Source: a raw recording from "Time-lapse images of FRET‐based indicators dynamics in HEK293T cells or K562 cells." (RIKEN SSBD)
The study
Clustered protocadherins are cell-surface adhesion proteins involved in neuronal self-recognition. FRET donor and acceptor versions are expressed in separate populations of live human HEK293T cells, which are mixed and imaged 24 h later. The collection compares original with optimized linkers, and matched with mismatched protocadherin pairs.

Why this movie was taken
It is one of several recordings of a mismatched pair with optimized linkers. Donor cells express mouse γB2 with mTurquoise2 in EC1; acceptor cells express γB2 whose EC2-EC3 come from γA3, with Venus in EC5. Both lack the intracellular domain. Top, cyan: donor (405 nm excitation). Bottom, yellow: acceptor excited directly at 515 nm, not a FRET channel. Both panels show the same 27.6 x 7.2 µm field, one confocal plane, 0.046 µm per displayed pixel. 60 frames, about 1.05 s apart, 0 to 61.8 s. Between frame 10 (9.4 s) and frame 11 (10.5 s) a 515 nm pulse was aimed at an undrawn 2.8 µm circle, about 38% from the left and 48% from the top of each panel. In this assay, donor brightening there would indicate FRET. Images are lightly smoothed, with fixed contrast per channel and no drift or fading correction; the brightest pixels saturate.

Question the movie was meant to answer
Does donor signal at the targeted contact change after the acceptor is bleached, or not, for this mismatched pair?

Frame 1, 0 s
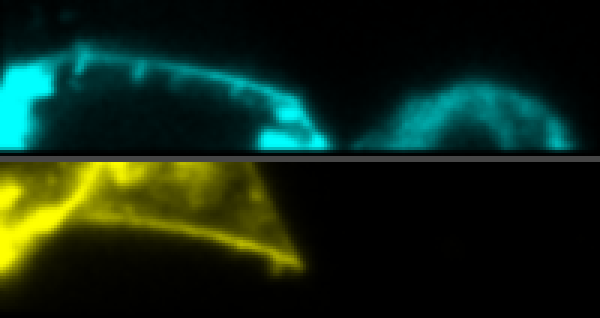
Two HEK293T populations display engineered protocadherins on their surfaces, and here a donor cell lies against an acceptor cell. In known protocadherin structures, molecules on apposed membranes bind head to tail, EC1 to EC4 and EC2 to EC3. Binding should therefore bring mTurquoise2 in EC1 close to Venus in EC5, so that Venus drains donor energy. Here the acceptor's EC2-EC3 come from γA3, so EC1 and EC4 still match but the EC2:EC3 interface does not, and stable trans-binding is expected to fail. Bleaching Venus tests this: if FRET occurs, donor emission at the contact should rise.

At this pre-bleach baseline, a thin mTurquoise2 line along the donor cell's edge coincides with a Venus line along the acceptor cell's edge, including at the target site. Both proteins thus reach the shared border, but light microscopy cannot show whether they bind; HEK cells' own adhesion molecules could hold the membranes together. The donor cell's dark interior is probably nucleus, its saturated masses probably protein in secretory compartments, and the short spurs inward from the contact perhaps membrane folds or vesicles. Venus is stronger along an oblique border, possibly between two acceptor cells, where matched binding could occur. A second donor cell has no visible acceptor partner.

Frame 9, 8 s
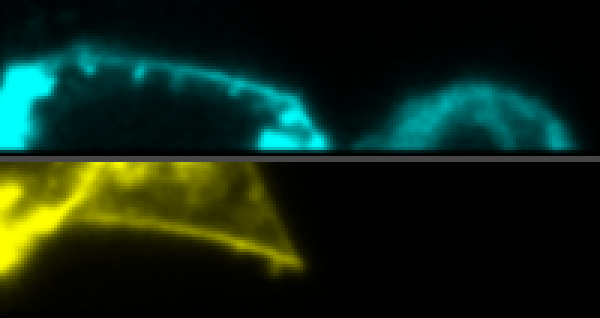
Before the pulse, the contact between donor and acceptor cell holds steady: mTurquoise2 and Venus still follow the same border, and neither cell retracts or spreads. Surface supply and loss of both proteins are therefore roughly balanced on this timescale, though this says nothing about whether the γB2 and γB2/γA3 molecules bind. The donor line at the target stays within about 2% of its mean, so there is no upward drift to mimic FRET release. Venus along the contact falls by roughly 5%, probably fading from imaging.

The donor cell's membrane is locally active. The spur nearest the oblique Venus border does not shorten but swings: its inner end slides about 0.4 µm along the contact over about 6 s, then condenses into a brighter bead while its base dims. The neighbouring spur stays put. This would fit a fold or tubule being dragged beneath the membrane, or a vesicle at its tip. Neither spur has a clear Venus counterpart, so these are probably donor membrane alone, and no transfer of acceptor protein is evident.

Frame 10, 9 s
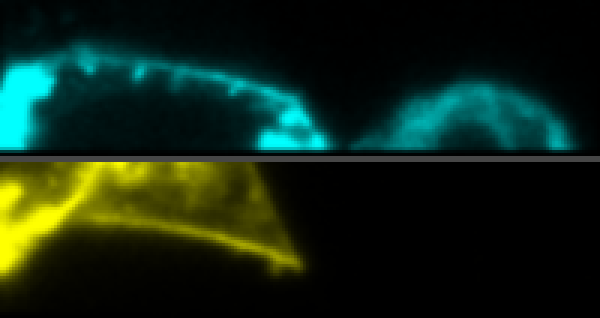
In this last frame before the pulse, the donor-acceptor contact has not visibly changed. mTurquoise2 and Venus still run together through the target site, and the Venus line there is unbroken, so any FRET acceptors at the contact are still intact. The small differences in brightness along the border are no larger than frame-to-frame flicker. The donor spurs also hold their places: the bead at the end of the one nearest the oblique Venus border persists where it was a second ago, so that activity has paused for now.

A small donor spur also sits on the membrane at the target. If it is a fold or vesicle lying just inside the donor cell, its mTurquoise2 is probably out of reach of acceptor Venus. It would then dilute any FRET-dependent rise, and its own movement could mimic a change. A convincing rise should therefore follow the contact line itself and appear as Venus is lost.

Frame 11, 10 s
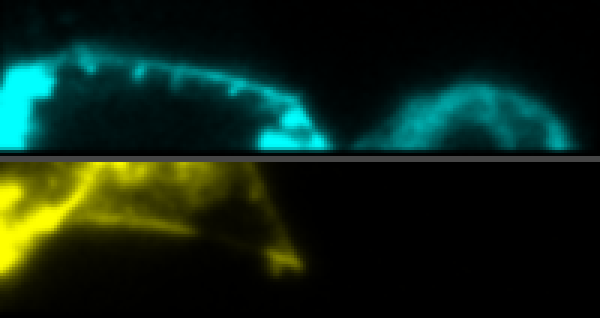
The pulse has destroyed most of the Venus fluorescence at the target, so the acceptor cell's border is now almost dark for about 3 µm, between bright stretches on either side. The protocadherin itself is presumably still there; only its fluorophore is disabled, so any mTurquoise2 nearby should lose its FRET acceptor at once.

The donor cell's contact line nevertheless does not visibly brighten along the bleached stretch, and the spur there is unchanged. This first result fits little or no FRET, as expected if the mismatched EC2:EC3 interface prevents trans-binding. A small rise within the flicker, or few bound pairs among many free donors, could still go unnoticed.

Venus inside the acceptor cell also dims beside the contact, with a softer boundary. Internal protein, probably in the ER, lay in the beam too, and some may already be mixing. The sharper ends of the membrane gap suggest little lateral exchange so far.

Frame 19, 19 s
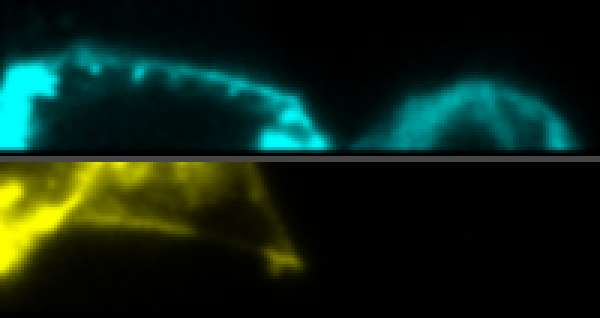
About nine seconds after the pulse, the donor-acceptor contact still shows no sign of FRET release. mTurquoise2 along the bleached stretch is level with its value before the pulse, apart from a flicker of a few per cent around 14 s, so no delayed lasting rise has appeared. Because loss of the acceptor should free donor emission at once, this strengthens the reading of little or no FRET, though weak binding is not excluded.

Venus has barely returned to the gap in the acceptor membrane, and the gap's ends stay as sharp as at first. Freely diffusing membrane proteins would probably have blurred those ends by now, so the engineered γB2/γA3 protein appears to move slowly. Cis association or crowding could slow it; immobility alone does not show trans-binding. The Venus-poor zone inside the cell refills slightly, mostly in the first 5 s, then largely persists, so internal mixing is partial.

In the donor cell, the spur nearest the oblique Venus border thins behind its bead, and the bead creeps about another 0.3 µm along the contact. This might be a tubule pinching off a vesicle, but a shift out of the focal plane could look the same.

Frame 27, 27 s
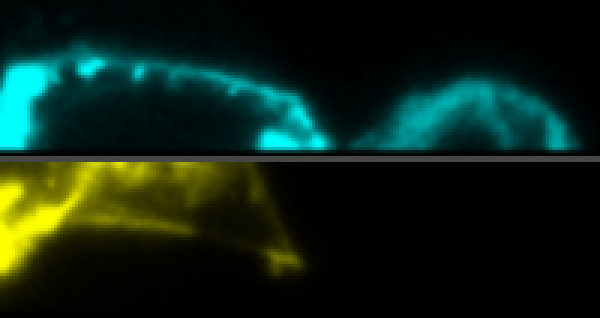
The donor cell is moving mTurquoise2-labelled protocadherin out of its bright internal store toward the contact. A lobe of that store draws out into a finger at 21-22 s. By 23-24 s it is a thin tubule whose tip reaches the contact while its rear still touches the store, and by 25 s it has come free. It then shortens, taking in the bead at the membrane, into a compact bright cluster by 26-27 s, while the store loses its lobe. Covering about 1-1.5 µm in some 5 s suits motor-driven transport on microtubules, so this is probably a secretory or endosomal tubular carrier. The cluster has reached the membrane, but neither docking nor fusion is shown. The bead could likewise be a carrier, which weakens my earlier idea of a tubule pinching inward.

At the donor cell's other end, beyond the target, a second store also changes: its upper lobe thins between about 14 and 24 s from a block to a streak along the membrane. It may be redistributing or leaving the focal plane.

The carrier lies outside the bleached stretch, so it is traffic, not FRET release. At the target, mTurquoise2 shows no sustained rise while the acceptor membrane's Venus gap remains largely unfilled about 17 s after the pulse, again favouring little FRET and slow Venus exchange.

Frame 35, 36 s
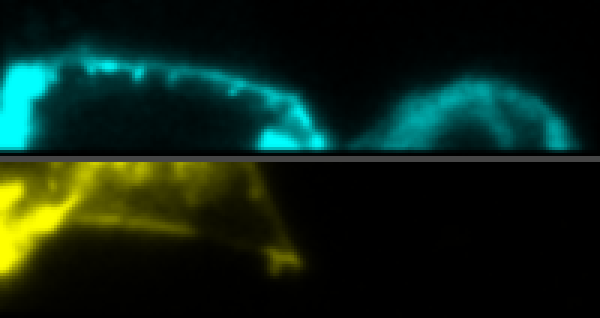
The donor cell's newly delivered mTurquoise2 cluster is now being laid out along the contact. It is still compact and oblique at 27-28 s. By 30-31 s it flattens against the membrane, and by 36 s it forms a short strip whose brightest part has shifted toward the neighbouring spur, leaving only a small stub at its original site. The strip remains bright and bounded rather than fading into the membrane, so it is probably a tubular carrier sliding or lying just beneath the surface. Fusion with slow lateral spread is possible, and one focal plane cannot separate the two.

At the target, the donor line shows no sustained rise; its small spur looks slightly more distinct, but that is local and within flicker. The acceptor's Venus gap remains nearly empty with its ends in place 26 s after the pulse. Venus is fading slowly along the whole acceptor border, which would mask a little return, but the ends have not blurred, so the evidence still favours little FRET and slow exchange of γB2/γA3.

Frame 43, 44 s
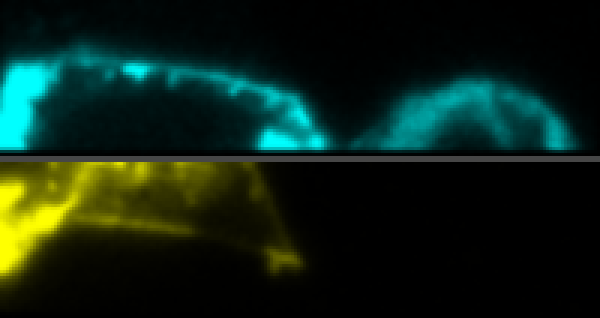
The donor cell's mTurquoise2-rich carrier slides along the contact as a unit and meets the neighbouring spur. Its bright strip reaches the spur at about 39-40 s, the space between them fills by 41 s, and by 43-44 s they form one compact patch, with only a faint stub left behind. The membrane it passed is not left brighter, which argues against the fusion and lateral spread I allowed earlier. A carrier just beneath the surface is more likely, now covering about 1 µm in 8 s, slower than its trip from the store. Short motor-driven steps or cortical actin could move it. The carrier and spur may have fused or may only overlap.

This patch is about 4 µm from the target centre, so it is not FRET release. The donor line at the target shows no sustained rise, and the acceptor's Venus gap stays mostly empty 34 s after the pulse, so the reading of little or no detectable FRET holds.

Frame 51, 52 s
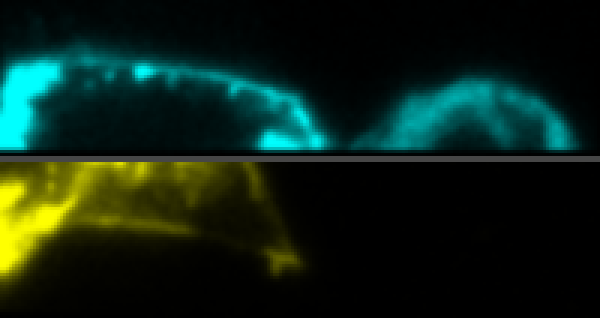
The donor cell's transport carrier slows and condenses instead of continuing along the contact. Its trailing end draws in while its leading end barely advances, so the patch that was elongated at 44 s is a compact spot by 49-52 s. A tubule rounding up or tethering beneath the membrane would fit. Fusion is less likely, because the adjoining membrane gains no mTurquoise2.

Behind it, the stub left along its path resolves into a separate small spot, and a fainter one appears deeper in the cell from about 48 s and sharpens by 51-52 s. These are probably vesicles or carrier remnants, though they may have entered the focal plane. The bright internal store also pushes its upper lobe about half a micrometre along the border, perhaps preparing another carrier, but nothing detaches.

At the target, mTurquoise2 still shows no sustained rise, and the acceptor's Venus gap remains mostly unfilled 42 s after the pulse. The mismatched pair therefore continues to show no detectable FRET release.

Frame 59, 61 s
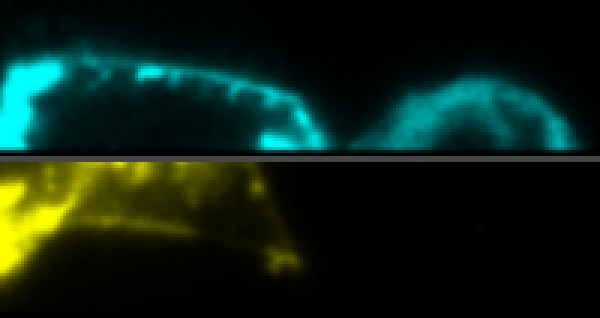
The donor cell's carrier was only pausing when it condensed. From about 53 to 57 s, its leading end stretches roughly 0.3 µm further along the contact while its trailing end stays where the neighbouring spur was met, and it then holds as a short strip. Stretching and shortening in turn fits a tubule pulled intermittently by motors or cortical actin; the fixed rear end suggests it may be tethered at the spur, though the lasting rounding up I suggested did not follow. Behind it, one small spot gains a faint oblique link to the membrane, perhaps a remnant tubule. The internal store's upper lobe reaches furthest at about 57 s, then draws back about 0.3 µm and releases no new carrier.

In the acceptor cell, a diffuse Venus streak on the border away from the donor condenses into a bead by 56-57 s, probably a vesicle or fold, though focus could contribute.

At the target, mTurquoise2 shows no sustained rise and has drifted about 6-8% below its value before the pulse, while the Venus gap remains largely unfilled 51 s after bleaching. This mismatched pair therefore gives no detectable FRET release, consistent with failed trans-binding. In two recordings of matched γB2 pairs made the same way, the donor line jumped by about 20-40% within a second of the pulse, so the assay can show such a rise.

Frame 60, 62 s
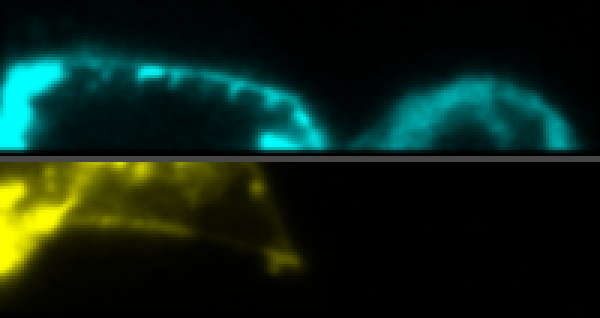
The system did not visibly change in this last second. The donor cell's carrier holds as a short strip beneath the contact, the internal store keeps its shape, and the acceptor cell's Venus bead stays on the border away from the donor. The faint oblique link between a remnant spot and the membrane is still there, so it was not a single-frame flicker, but it is too faint to identify.

At the target, the donor cell's mTurquoise2 remains level while the acceptor's Venus gap is still largely unfilled, about 51-52 s after the pulse. The acceptor fluorophore thus stayed disabled throughout, and Venus replacement cannot explain the missing donor rise. The simplest reading is that γB2 and γB2/γA3 reach the same border without enough trans-binding to produce detectable FRET, probably because EC2:EC3 is mismatched. The donor change at the pulse was at most about 2%, within flicker, whereas matched pairs recorded the same way rose by about 13% (chimera with chimera) to 40% (γB2 with γB2). Weak binding, or few pairs among many free donors, remains possible below that limit.

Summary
Two HEK293T populations carry engineered protocadherins to one shared border. Trans-binding would bring mTurquoise2 on donor γB2 close to Venus on acceptor γB2/γA3, but the mismatched EC2:EC3 interface should prevent this. Through 9.4 s both proteins line the contact without visible change. By 10.5 s the pulse has disabled Venus along about 3 µm of acceptor membrane and in the adjoining interior, while the donor line shows no clear rise. The Venus gap remains largely unfilled, with sharp ends, at 62 s, so γB2/γA3 exchanges slowly.

Meanwhile the donor cell moves stored protein. At 21-22 s a tubule draws out of the internal store, spans to the contact by 23-24 s and is free by 25 s; by 27 s it is a compact cluster at the contact. It flattens by 36 s, meets a neighbouring spur by about 41 s, condenses by 49-52 s, then stretches forward by 57 s with its rear still at the spur, and holds. This is probably a carrier sliding beneath the membrane, although fusion was not excluded. A second store beyond the target thins over the movie, by redistribution or loss of focus.

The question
Donor signal at the targeted contact does not change in the way FRET predicts. Losing Venus should free mTurquoise2 emission at once and along the contact line. Between 9.4 and 10.5 s Venus there falls to about a tenth, while the donor line changes by only 1-2%, within its flicker. No sustained rise follows, and by the end the line has drifted 6-8% down. The carrier brightens outside the bleached stretch.

The assay can detect a rise: in two matched γB2 recordings the donor line jumped by about 20% and 40%, and in one chimera-chimera recording by about 13%. Two other recordings of this mismatched pair changed by 3% or less. The movie therefore argues against FRET of the matched size. A rise of a few per cent could be hidden by flicker, unbound donors or weak binding, and absent FRET does not prove absent binding.

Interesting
First, the carrier crossed from store to contact in seconds, then crept about 2.5 µm along it without leaving brighter membrane behind. It may switch from microtubules to cortical actin. I am confident it moved, but unsure of its identity. Rab markers, a pH-sensitive tag for fusion, and nocodazole or latrunculin would test this.

Second, the acceptor's Venus gap persisted for about 50 s, returning only from about 12% to 17% after allowing for fading, while the darkened interior refilled further, from about 21% to 36%. Gaps persisted much the same in matched recordings, so slow exchange marks neither binding nor its absence. Cis assembly or crowding could slow surface protein, while poor ER continuity could limit internal mixing. FRAP on contact-free membrane, with cis-binding mutants and an ER marker, would separate these.

Third, Venus is much stronger along the oblique border, possibly between two acceptor cells, than at the donor contact. Matched chimeras may accumulate there by trans-binding, as γB4 without its intracellular domain does between HEK293 cells (PMC11830823), but two labelled membranes, tilt or expression could explain it. My confidence is low; z-stacks and trans-binding mutants would help.

